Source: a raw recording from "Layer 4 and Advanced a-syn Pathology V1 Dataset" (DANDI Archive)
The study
Alpha-synuclein preformed fibrils, which seed Lewy-like aggregates, were injected into mouse primary visual cortex (V1), and neuronal calcium was imaged there in vivo: in layer 4 at 3-6 months after injection, and in other mice at an advanced stage of pathology.

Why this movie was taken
It is one of many runs, spontaneous or visually stimulated, collected to follow V1 activity; it was not chosen for what it shows and may be uneventful. Live Scnn1a-Cre:GCaMP8s mouse, 6 months after injection; fibrils or control is not stated. GCaMP8s, mainly in layer 4 excitatory neurons, brightens when they fire; it does not label aggregates. The run is labelled DG, read as drifting gratings; stimulus times are not stored. Two-photon, one plane. Left: fluorescence, fixed contrast. Right: same field, dF/F over each pixel's 30th percentile in this clip, 0% (black) to +122% (white); fine speckle is noise, embossed edges are tissue motion. 150 frames, 0-59.6 s, 0.4 s apart, each averaging 4 raw frames (10 Hz), so fast events are blurred; excerpt of raw frames 114-713 of 1500. Rigidly aligned; bleaching not corrected. Spatial scale not recorded; orientation may be rotated or mirrored.

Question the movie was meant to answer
Which cells, if any, change in calcium signal during this run, when, and are the changes isolated or shared across the field?

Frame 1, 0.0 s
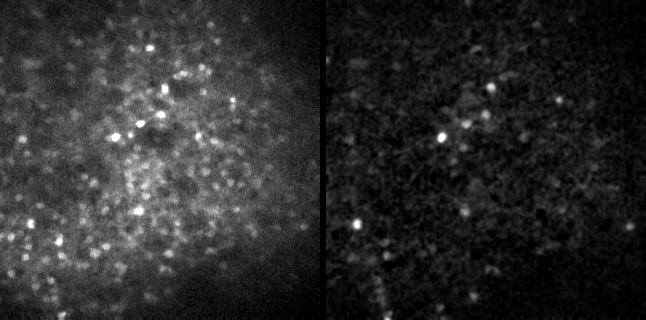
These are mainly layer 4 excitatory neurons of mouse V1, the main cortical recipients of visual thalamic input, which pass it to neighbouring layer 4 cells and to layer 2/3 while local inhibitory cells, largely unlabelled here, restrain them. Each spike opens voltage-gated calcium channels; calcium binds GCaMP8s, which brightens and then fades as the cell clears the calcium. In healthy mouse V1, most layer 4 neurons can be driven by some drifting grating (PMC7092962), but each prefers certain orientations, so any one grating should excite a subset most strongly, while arousal and locomotion can shift many cells together. The experiment asks how that activity fares after fibril seeding, but this animal's treatment is not stated, so nothing here can be assigned to synuclein.

The network is already active on two scales. Among the many labelled somata, two neurons, one left of the central dark gap and one in the lower-left cluster, stand near the top of the dF/F range, and a handful of others, including one above the gap and several in a short row beside it, are moderately raised. They have probably just fired or are still clearing calcium. Several bright cells barely exceed their own baseline, so their brightness may reflect more indicator or sustained resting calcium. The neuropil between them is weakly raised almost everywhere, by about 12%, so axons and dendrites across the field probably share some input at this moment. One frame cannot say whether the active cells fired together or to a grating.

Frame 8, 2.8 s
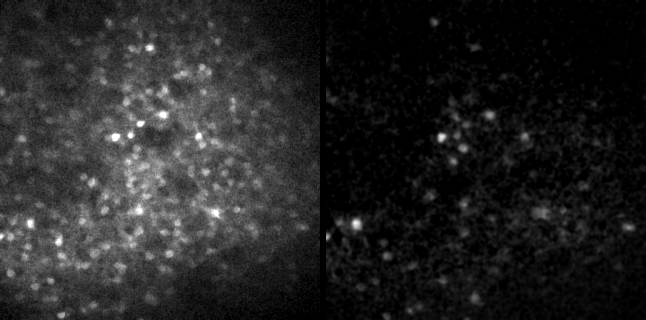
A weak shared wave crests and ends while the strongly active set partly turns over. Neuropil is raised across the field, reaches about 18% above baseline at 1.6 s, then falls to a few percent by 2.8 s. The fall is steepest in the upper and left-central field, while the lower field keeps some signal. Common thalamic, recurrent or arousal-related drive to axons and dendrites probably eased, more in some patches than others.

The neuron left of the central gap and the one in the lower-left cluster remain well above baseline throughout, though the first has dimmed, so they are probably still firing, or have fired again, since a single GCaMP8s transient should largely decay within this interval. A cell above the gap fades after about 0.8 s and another to its upper right after 1.6 s, as expected once firing stops and calcium is cleared. Two just below the gap's left end rise from about 1.6-2.0 s, one of them weakly, and one in the lower right appears at 2.4-2.8 s.

Not all of this need be spiking. The lower-right cell sat at or below its own baseline before appearing, and several dim somata come and go around the same time, so a small axial shift may have moved cells through focus. The wave cannot be tied to a grating from one cycle.

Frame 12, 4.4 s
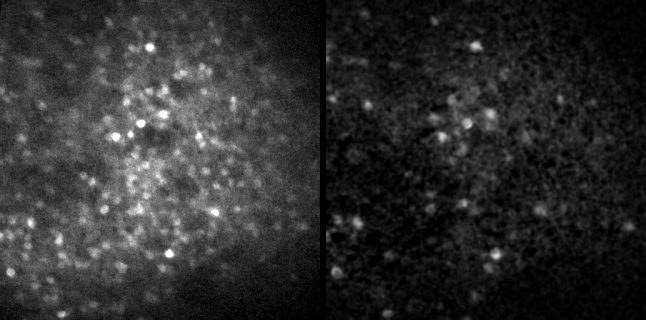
The network hands activity to a partly new set of neurons as a weak, diffuse signal builds. The lower-left neuron stays bright through 3.6 s and then falls steeply, so its firing has probably slowed or stopped and calcium is being cleared. The cell right of the gap peaks around 3.2-3.6 s and fades, as do the two below the gap's left end. Meanwhile a neuron high in the field climbs from about 3.6 s, and one low in the centre brightens mainly at 4.0-4.4 s, along with a cell on the gap's upper-left edge. The neuron left of the gap remains raised, suggesting continued firing.

Neuropil brightens from 4.0 s, most clearly in the upper and central field, while many somata stay near baseline. That could reflect shared thalamic or recurrent input to dendrites and axons, with only some cells reaching threshold. A focal shift remains possible, since several lower-left somata drop below baseline at 4.4 s. Without stimulus times, a grating response cannot be inferred.

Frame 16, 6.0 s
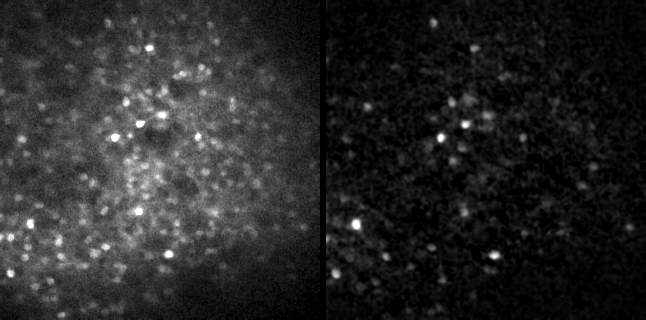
A few scattered neurons are strongly active while the diffuse signal subsides. The neurons left of the central gap and on its upper-left edge, and the lower-left neuron, all jump by 4.8 s and stay high to 6.0 s, suggesting repeated firing. A cell nearer the lower-left corner peaks at 4.8 s and then partly fades, more like a brief burst being cleared. At 4.8 s thin processes also stand out, one running from the upper-left-edge cell toward its neighbour and one above the corner cell, probably dendrites carrying spike-driven calcium.

However, somata looked broader and fainter at 4.4 s and compact at 4.8 s, so a return to focus may explain part of this synchrony and the processes' appearance. The lower-left neuron's earlier fall may therefore have been partly focal, not a clear stop in firing.

Neuropil drops by 6.0 s and the neuron high in the field dims, while the low central cell stays bright. Shared input may have waned, leaving sparse activity.

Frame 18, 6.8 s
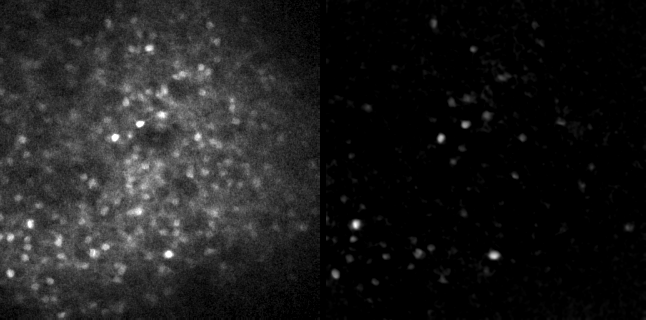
Shared activity appears to be withdrawing, leaving a few neurons whose calcium is mostly falling. Neuropil, already waning at 6.0 s, drops across nearly the whole field by 6.4 s and stays near or below its baseline at 6.8 s, probably because axons and dendrites carry less common input as thalamic, recurrent or arousal-related drive eases. The neurons left of the central gap and on its upper-left edge dim stepwise, as does the corner cell, consistent with slowed firing and calcium clearance. The lower-left neuron and the low central cell dim less and remain the strongest, so they may still be firing.

Against this decline, a soma in the lower-left cluster rises weakly from 6.4 s, and a small one below and right of the gap appears at 6.8 s. Either could be isolated spiking, but faint edge-like texture high in the field suggests slight motion. Somata remain distinct as neuropil falls, so simple defocus is unlikely to explain the drop, though a small axial shift could contribute.

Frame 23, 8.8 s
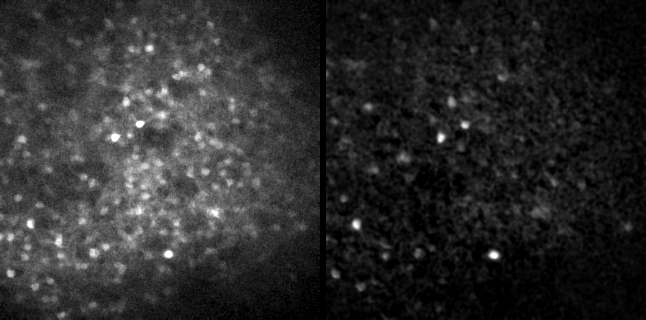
Shared activity is returning, and a few already active neurons are strengthening with it. Neuropil sits several percent below its baseline through 7.6 s, then rises from 8.0 s to about 12% above it by 8.8 s, most in the upper field and least in the lower field, although the lower-left cluster does join. Axons and dendrites are probably receiving renewed common drive that takes most somata little above baseline.

The neuron left of the central gap declines until 7.6 s, stays low, then jumps at 8.8 s. Its upper-left-edge neighbour and a cell above it climb more gradually, suggesting renewed firing. The lower-left neuron dips and recovers, while the low central cell strengthens by 7.6 s, before the neuropil, so its firing need not follow that shared signal.

As at 4.0-4.8 s, a diffuse rise precedes jumps in the cells beside the gap, but two episodes cannot establish grating-locking. The cell on the gap's upper edge, strong in the last wave, stays weak in this one, so the wave does not recruit the same neurons each time.

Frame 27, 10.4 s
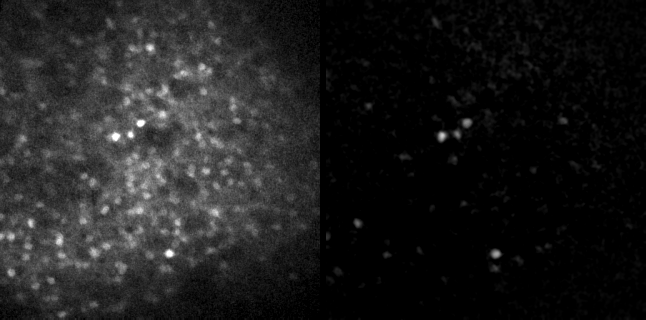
Shared activity holds for about another second and then collapses, leaving a few neurons still active. Neuropil stays diffusely raised through 10.0 s, then falls to or below baseline across the field by 10.4 s, most deeply in the lower left, as common drive to axons and dendrites probably wanes. Rises near 4 and 8 s and falls near 2.4, 6.4 and 10.4 s hint at a roughly 4 s rhythm. Repeated gratings or fluctuating arousal could produce that, and three falls establish neither.

The neurons left of the central gap and on its upper-left edge dim somewhat but outlast the shared signal, suggesting continued firing, while the cell above them largely fades by 9.6 s. A small soma between the pair, modestly raised in the first few seconds and then quiet, brightens at 9.6 s, peaks at 10.0 s and partly fades, probably a short burst. The low central cell stays strong until 9.6 s, then weakens.

The lower-right cell's rise at 9.2-9.6 s and the lower-left neuron's dip and partial recovery are less certain, because streaked texture at 9.6 s suggests motion.

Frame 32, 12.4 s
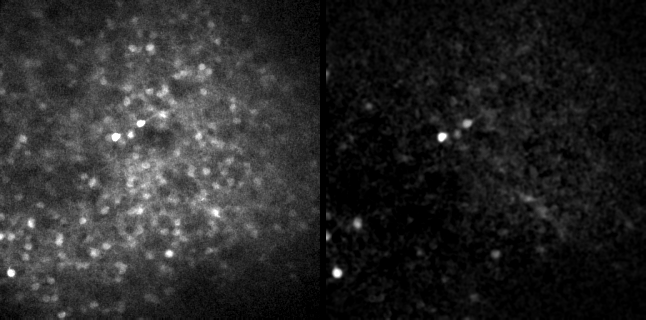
Another wave of shared activity is building, and again a few neurons respond far more strongly than the rest. Neuropil stays below baseline through 11.2 s, then rises from 11.6 s across the central, upper and right field but less in the lower left. With onsets near 4, 8 and 11.6 s, following a wave that was already under way when the clip began, this strengthens the case for a roughly 4 s rhythm, though repeated gratings and fluctuating arousal both remain possible.

The neuron left of the central gap fades until 11.2 s, then climbs to near the top of the range by 12.4 s, as it has been in each wave so far. The lower-left neuron partly recovers at 12.4 s. The corner cell switches on at 11.6 s and is intense by 12.0 s, probably a burst, though most neurons around it stay quiet. The low central cell instead declines from 11.6 s, so its firing is not tied to this shared drive.

An elongated signal in the lower right at 12.0-12.4 s may be active dendrites, but motion could contribute.

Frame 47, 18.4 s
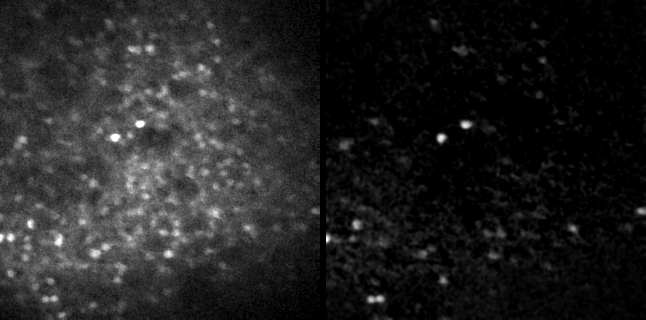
The network hands activity to new neurons in the lower field while another diffuse wave comes and goes. Neuropil is raised at 13.6 s, drops by 14.4 s except in the right and lower central field, rebuilds from about 16.0 to 17.6 s, then collapses at 18.4 s in the upper, central and right field, while the lower-left and lower-central patches keep much of their signal. Falls near 2.4, 6.4, 10.4, 14.4 and 18.4 s are about 4 s apart, a regularity that favours repeated visual drive over wandering arousal, though without stimulus times this stays a guess.

The corner cell fades by 13.6 s, as after a brief burst. A neuron near the bottom peaks at 14.4-15.2 s. An adjacent pair switches on in the trough, at 14.4 s, and both cells stay near the top of the range through the next wave to about 17.6 s, probably sharing local input on a schedule of their own. A neuron at the right margin is active over much the same seconds. The lower-left neuron strengthens by 15.2 s. The two cells beside the gap stay intense through the 14.4-15.2 s trough, so their firing now outlasts the shared drive.

Streaks at 18.4 s suggest motion, making small new lower-field signals doubtful.

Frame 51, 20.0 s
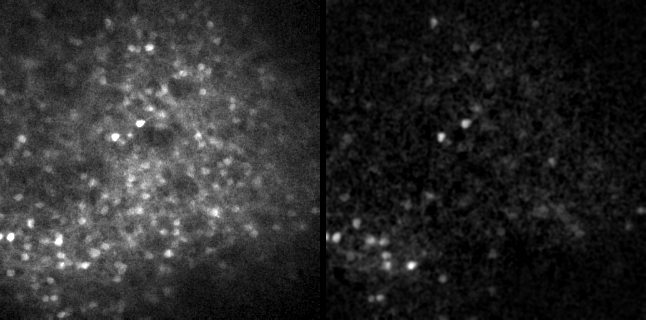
Activity shifts to a local group in the lower-left cluster, during the trough of the wider wave. Neuropil there rises at 18.8 s and remains raised at 19.2 s, while central and upper neuropil is close to baseline by 19.2-19.6 s. A soma near the left edge and one at the cluster's right side begin brightening at 18.8 s and become intense by 19.2 s, probably with bursts. Several neurons between them follow in steps through 20.0 s, as the first two dim slightly.

This patch fell with the rest of the field near 6.4 and 10.4 s but hardly at all near 14.4 and 18.4 s. It therefore probably shares the common drive and also receives input of its own, perhaps from a different part of visual space or a stimulus that suits these cells, with local excitation possibly spreading it. Compact somata rising at different times make a shared focal shift an unlikely full explanation, though motion may contribute at the start.

The adjacent pair near the bottom fades as calcium clears. The two gap cells have lost about a third of their signal since the last wave but remain clearly raised. Central and right neuropil lifts slightly at 20.0 s, possibly the next wave.

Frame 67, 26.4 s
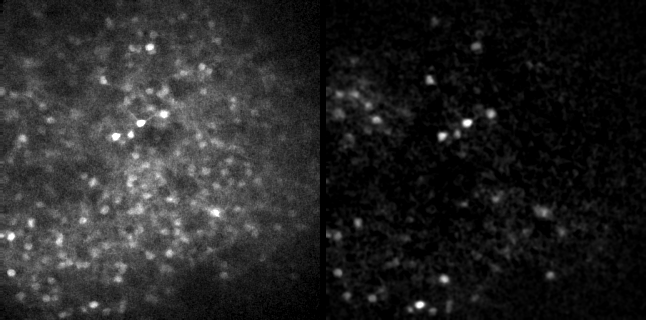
Activity moves out of the lower-left group and, by the end, into another local patch. The lower-left somata stay strong in staggered fashion, some already past their peak and others brightest around 21.6-22.0 s, and most fade by 23.2 s as calcium clears. Diffuse neuropil signal crests near 21.6 s, ebbs by 22.8 s, rises strongly at 24.4 s, dips at 24.8 s, crests again across the whole field at 25.6 s, and is back near baseline in most regions by 26.4 s. The falls near 22.8 and 26.4 s keep the 4 s spacing; the brief dip at 24.8 s does not belong to it.

A neuron high in the field is active from 22.0 to 26.0 s. The corner cell bursts again at 24.4 s, with a process above it probably carrying dendritic calcium, and fades by 26.4 s. The two gap cells weaken by 22.0-23.2 s, then recover, the left one first. By 26.4 s their row is active, with thin processes, probably dendrites, near the upper-left-edge cell.

Several upper-left somata and their neuropil are still raised at 26.4 s as the rest of the field quietens. Like the earlier lower-left episode, this suggests extra local drive, although motion could contribute to the fine texture there. A bottom neuron is also intense, probably from a separate burst.

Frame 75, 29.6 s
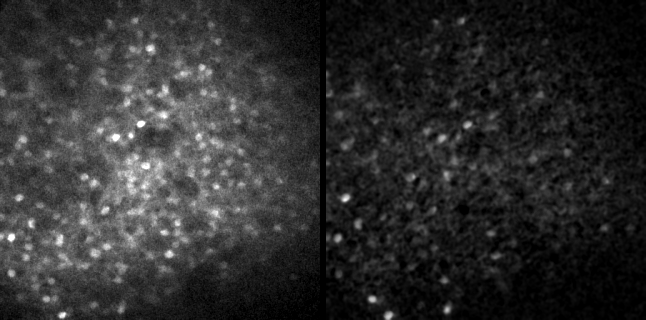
Local activity gives way to a field-wide rise while the most persistent neurons quieten. The upper-left group fades gradually from 26.8 s to 28.4 s as calcium is cleared, its neuropil holding up until about 28.0 s. A lower-right patch of neuropil and somata strengthens at 26.8 s, and lower-left neuropil rises at 27.6 s, again suggesting that patches receive some drive of their own. Along the bottom edge, the neuron bright at 26.4 s fades, a neighbour is intense by 27.6 s, and a third appears by 29.2 s. A lower-central neuron is intense at 27.6-28.0 s, then decays over about a second, probably a brief burst.

Neuropil lifts weakly at 28.0 s, dips, then rises broadly by 29.2-29.6 s, about 4 s after the last crest, so the rhythm continues with a smaller event inside it. The two gap cells drop between 28.0 and 28.8 s and do not recover with this rise, so their coupling to the shared signal is not fixed. A left-edge neuron becomes intense at 29.6 s. Embossed texture then indicates motion, which may exaggerate the diffuse rise and weaken confidence in faint new somata.

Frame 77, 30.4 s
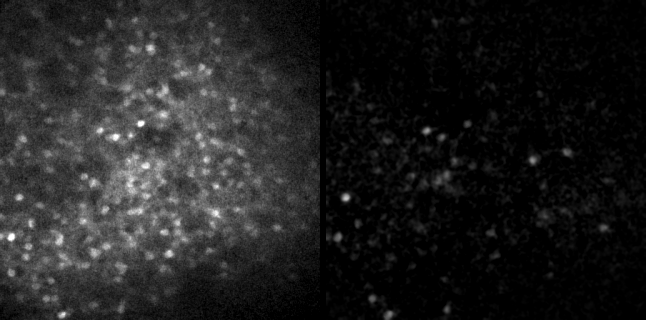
The shared activity collapses, leaving sparse firing and a small local patch. Neuropil stays diffusely raised at 30.0 s, though already weaker in the upper field, then drops to or below baseline almost everywhere by 30.4 s, probably as common drive to axons and dendrites ends. Falls near 26.4 and 30.4 s keep the spacing of the earlier ones. Repeated visual drive is a good candidate for such regularity but remains a guess without stimulus times.

As the wave ends, the neuron at the far left of the gap row switches on and peaks at 30.0 s, and two neurons to the right of the gap strengthen; all three outlast the neuropil, suggesting recent spiking. The left-edge neuron peaks at 30.0 s and stays strong. The two gap cells and the bottom-edge neurons keep dimming as calcium clears.

Neuropil just below the gap stays raised, so local drive may persist there. Compact somata at 30.4 s make simple defocus an unlikely full explanation for the collapse.

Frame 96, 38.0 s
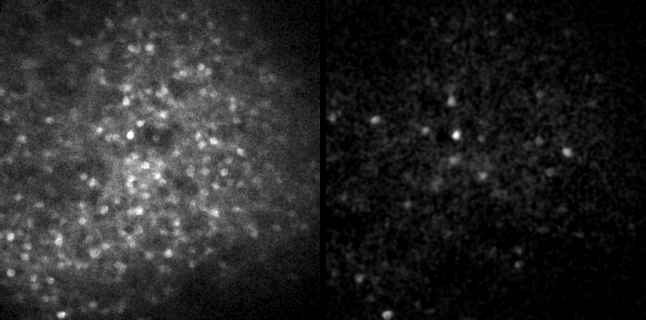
Firing passes between immediate neighbours beside the gap while shared drive stays low and then slowly returns. The far-left neuron of the gap row peaks near 32.8 s, stays strong at 34.4 s and then partly fades. At 35.2 s the small soma between the two gap cells becomes intense and remains so at 38.0 s, while the two gap cells have gone quiet. Their opposite courses show that these neighbours are not a fixed unit, probably because they differ in tuning or input. A neuron above them appears by 36.8 s.

The farther right-of-gap neuron stays raised throughout and peaks at 36.8 s, suggesting repeated firing. The patch below the gap outlasts the wider trough, then thins by 36.8 s.

Neuropil is lowest at 31.2 s, about 10% below baseline. It then climbs slowly to a small crest across the field at 33.6 s, slips back at 34.0 s, lifts again around 35.2 s and reaches a broader rise at 37.6-38.0 s. The crests near 33.6 and 37.6 s fall where the 4 s rhythm would place them, but they are much weaker than the earlier waves, so the common drive, or the response to it, has diminished.

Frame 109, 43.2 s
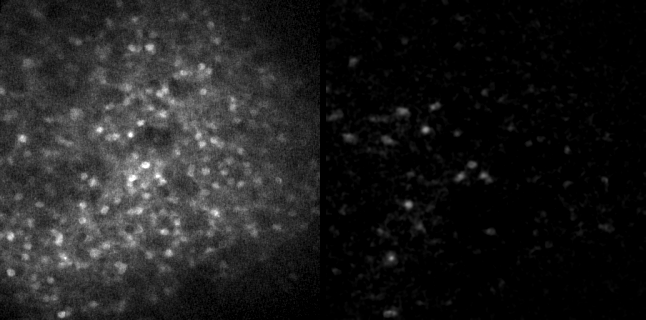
A weak but broad wave of shared drive comes and goes while the most persistent neurons finish firing. Neuropil drops by 38.8 s, rises across much of the field at 40.8 s and stays up for over a second, fading first in the lower left, by 42.0 s, while the upper field is still at its highest. It is gone from most regions at 42.4 s, apart from a faint patch between the lower left and the centre, and slightly below baseline almost everywhere by 43.2 s. These declines fall on the earlier 4 s series, though repeated visual drive is still a guess.

The small soma between the gap cells stays intense to 39.6 s, dims, rebounds for one frame as the wave arrives at 40.8 s, then fades, so part of its drive may be shared with the neuropil. The farther right-of-gap neuron dims more steadily; it has probably slowed firing and is clearing calcium. A neuron low in the centre begins at 39.2-39.6 s, peaks near 40.4 s and mostly fades by 42.4 s, like a short burst, while one above the gap brightens only around the wave.

At 43.2 s somata below the gap are raised as neuropil falls, suggesting local drive. Upper-left somata look stretched, so motion makes their apparent activation doubtful.

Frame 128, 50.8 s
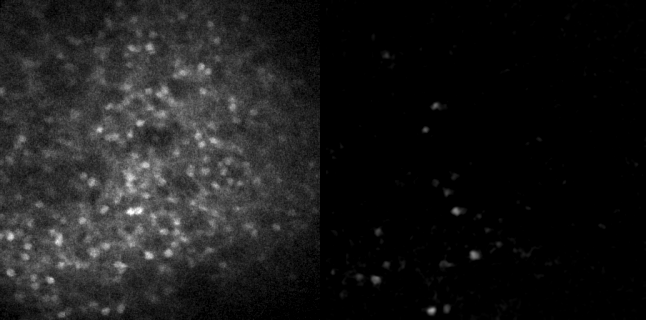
The network shifts from neurons around the gap to a scattered set lower in the field, then shared drive collapses. The far-left neuron of the gap row and the cell above it surge by 44.4 s and stay raised together through 49.6 s, probably firing repeatedly on common input. One of the somata below the gap peaks around 45.2 s and slowly fades, while several right-of-gap cells rise only around 44.4-47.2 s. By 48.4-49.6 s a lower-central neuron, one beneath it and one in the lower-left cluster strengthen, followed at 50.8 s by two bottom-edge cells that brighten even as the wave ends.

Neuropil is raised at 44.0-45.6 s, falls slightly below baseline by 46.4 s, lifts briefly at 47.2 s, dips again at 48.0 s across the field, returns by 49.6 s and collapses at 50.4 s to more than 10% below baseline. The falls at 46.4 and 50.4 s fit the 4 s series; the 48.0 s dip does not.

From 48.0 s even the inactive tissue matches the rest of the clip less well, and wavy lower-right texture appears at 48.4 s, so the imaged plane probably shifted a little. That may deepen these drops and favour some lower-field cells, though their somata stay compact and rise over several frames.

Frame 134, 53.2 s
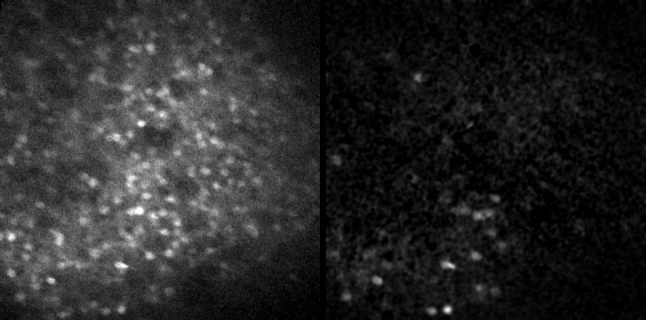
A local group in the lower-central field becomes active during the wider trough, as the lower-left group did at 18.8 s, supporting the idea that patches receive some drive of their own. Lower-field neuropil is raised from 51.2 s, most in the lower centre, while the upper field stays below baseline. The neurons there take turns: the cell beneath the lower-central pair is brightest at 51.2 s and one in the lower-left cluster at 51.2-51.6 s, then both dim as calcium clears, while the pair's left member is already fading. A cell to the pair's right and an elongated one lower down climb through 51.2-52.4 s and are strongest near 52.8 s, probably through shared input, local excitation or both. Of the two bottom-edge cells, one fades while the other stays intense, suggesting continued firing. A slight change of focal plane still lingers in these seconds and could favour some of these cells, but it would not make neighbours peak in sequence.

At 53.2 s neuropil rises across nearly the whole field within one frame. This may be the next shared wave, but many somata soften at the same moment, as at 4.4 s, so a focal shift may contribute, and may exaggerate the local cells' dimming.

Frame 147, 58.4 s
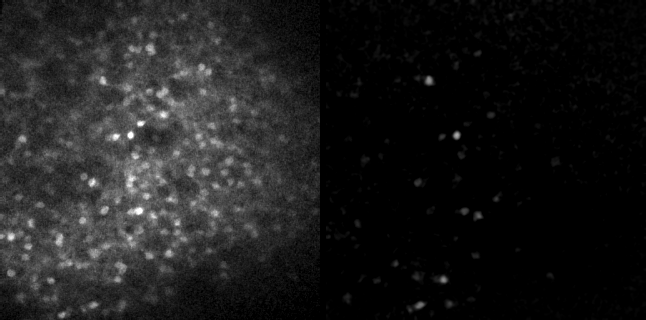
Two more waves of shared drive pass, each ending abruptly. Neuropil is brighter still at 53.6-54.0 s while somata look compact, so the rise at 53.2 s was probably a real wave and not mainly a focal shift. It collapses by 54.8 s, is raised again at 56.0-57.2 s, retreats first on the right, and is below baseline almost everywhere at 58.4 s. Falls near 50.4, 54.8 and 58.4 s support the roughly 4 s rhythm; repeated visual drive is still a guess.

A neuron near the lower-left corner, not the corner cell of the earlier bursts, peaks around 54.0-54.8 s and fades by 57.6 s, as calcium is cleared after a burst. The small soma between the gap cells rises moderately with the first wave and strongly with the second, peaking around 56.8-57.6 s; in the second its left neighbour, silent since about 32 s, also rises by more than half as much. An upper-left neuron switches on by 56.0 s. By 56.8 s the right member of the lower-central pair and the cell to its right are strong again, but not the left member. These cells outlast the neuropil, suggesting recent spiking, while a lower-field neuron emerges only at 57.6 s. Streaks at 56.0 s suggest motion, making faint signals then doubtful.

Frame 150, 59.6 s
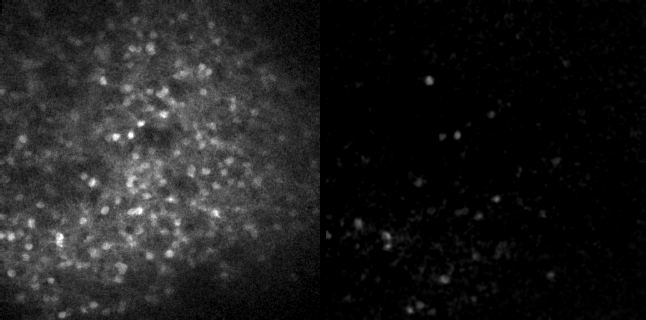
A few lower-left neurons become active in the trough after the last wave, while neurons that outlasted that wave quieten. Two touching somata in the lower-left cluster brighten, along with the lower-left neuron nearer the edge that was so active early in the clip, and so does a cell at the bottom edge. Neuropil climbs back toward baseline across the field at 59.2 s; at 59.6 s it slips again in the upper and central field but holds, just under baseline, in the lower left and lower centre. As at 18.8 and 51.2 s, lower patches may be receiving drive that the upper field is not, but this episode is much weaker and too short to judge, and the fine texture may include some motion.

The small soma between the gap cells dims stepwise, and the two lower-central cells fall mainly by 58.8 s, consistent with slowed firing and calcium clearance. The upper-left neuron dims less, so some firing may continue.

Over this clip, then, activity combines brief or sustained firing in scattered cells, local groups, and repeated shared neuropil waves. The 4 s rhythm, with a fall in every cycle from 2.4 to 58.4 s, favours visual drive without proving it, and nothing here reveals a synuclein effect.

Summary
Layer 4 excitatory neurons receive thalamic and recurrent input; their spikes admit calcium, which brightens GCaMP8s in somata and in the mixed axons and dendrites of the neuropil. Over this minute the network worked on three scales.

Scattered neurons fired briefly or for many seconds. The two gap cells surged repeatedly and dominated until about 28 s, the low central cell was strong from about 4 to 10 s, and the small soma between the gap cells took over around 35-40 s.

Local groups switched on in turn: lower left at 18.8-22 s, upper left near 26.4 s, and lower centre at 51-53 s, with weaker groups below the gap at 43.2 s and in the lower left again at 59.2 s.

Weak, broad neuropil waves rose and collapsed with a 4 s period. The first was already under way at 0.0 s, and a fall came in every cycle from 2.4 to 58.4 s, though the waves were weak between about 32 and 47 s. Common input probably drove them, while differently tuned inputs and local excitation selected the cells and groups. In layer 2/3 of mouse V1, too, gratings drive neuropil more reliably than neighbouring somata (PMC5519560).

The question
The movie answers this partly. Calcium clearly changes in individual somata: the gap and lower-left cells at 0.0 s, the gap cells with the low central cell at 8.8 s, and the small between-gap soma at 37.6 s. Some changes are isolated, some local (lower-left group at 20.0 s, lower-central group at 52.4 s), and the neuropil waves are shared, though most somata rise little with them and none of those examined keeps the 4 s beat itself once local neuropil is subtracted. Motion and focal shifts make faint or synchronous changes doubtful (4.4, 18.4 and 56.0 s; upper-left somata at 43.2 s; a slight change of plane at about 48-53 s), and uncorrected bleaching may contribute to the darker late dF/F. Without stimulus times or treatment, neither grating responses nor a synuclein effect can be judged.

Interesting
1. Neuropil falls recur every 4 s, about 9% on average. The same period appears in a grating run from another mouse but not in two spontaneous runs, one from this animal; two other grating runs show it weakly or not at all. This favours repeated gratings over arousal. The falls scale with tissue brightness, which argues against stray stimulus light, but blood absorption or axial motion could contribute. I am confident in the spacing, moderately in a visual cause. Test: motion-correct all 1500 raw frames and align the neuropil to stimulus, running and pupil records, with blank-screen runs as control.

2. Lower-left and lower-central groups become active as the wider field quietens (18.8 and 51.2 s, weakly at 59.2 s). Yet lower neuropil keeps the same 4 s beat, in phase and a little over half as strong as the upper-central field, so these episodes look like added local drive, not a delayed wave. Different retinotopic positions or tuning could cause this. I am fairly confident in the local activation, unsure of the cause. Test: map receptive fields and tuning patch by patch.

3. Immediate neighbours diverge: the gap cells are silent while the small soma between them is intense from 35.2 s, yet it and its left neighbour share an event near 56.8 s. This suggests different tuning or changing input. I am confident in the divergence, not its mechanism. Test: measure tuning and trial-to-trial correlations after neuropil subtraction, with simultaneous imaging of inhibitory cells.

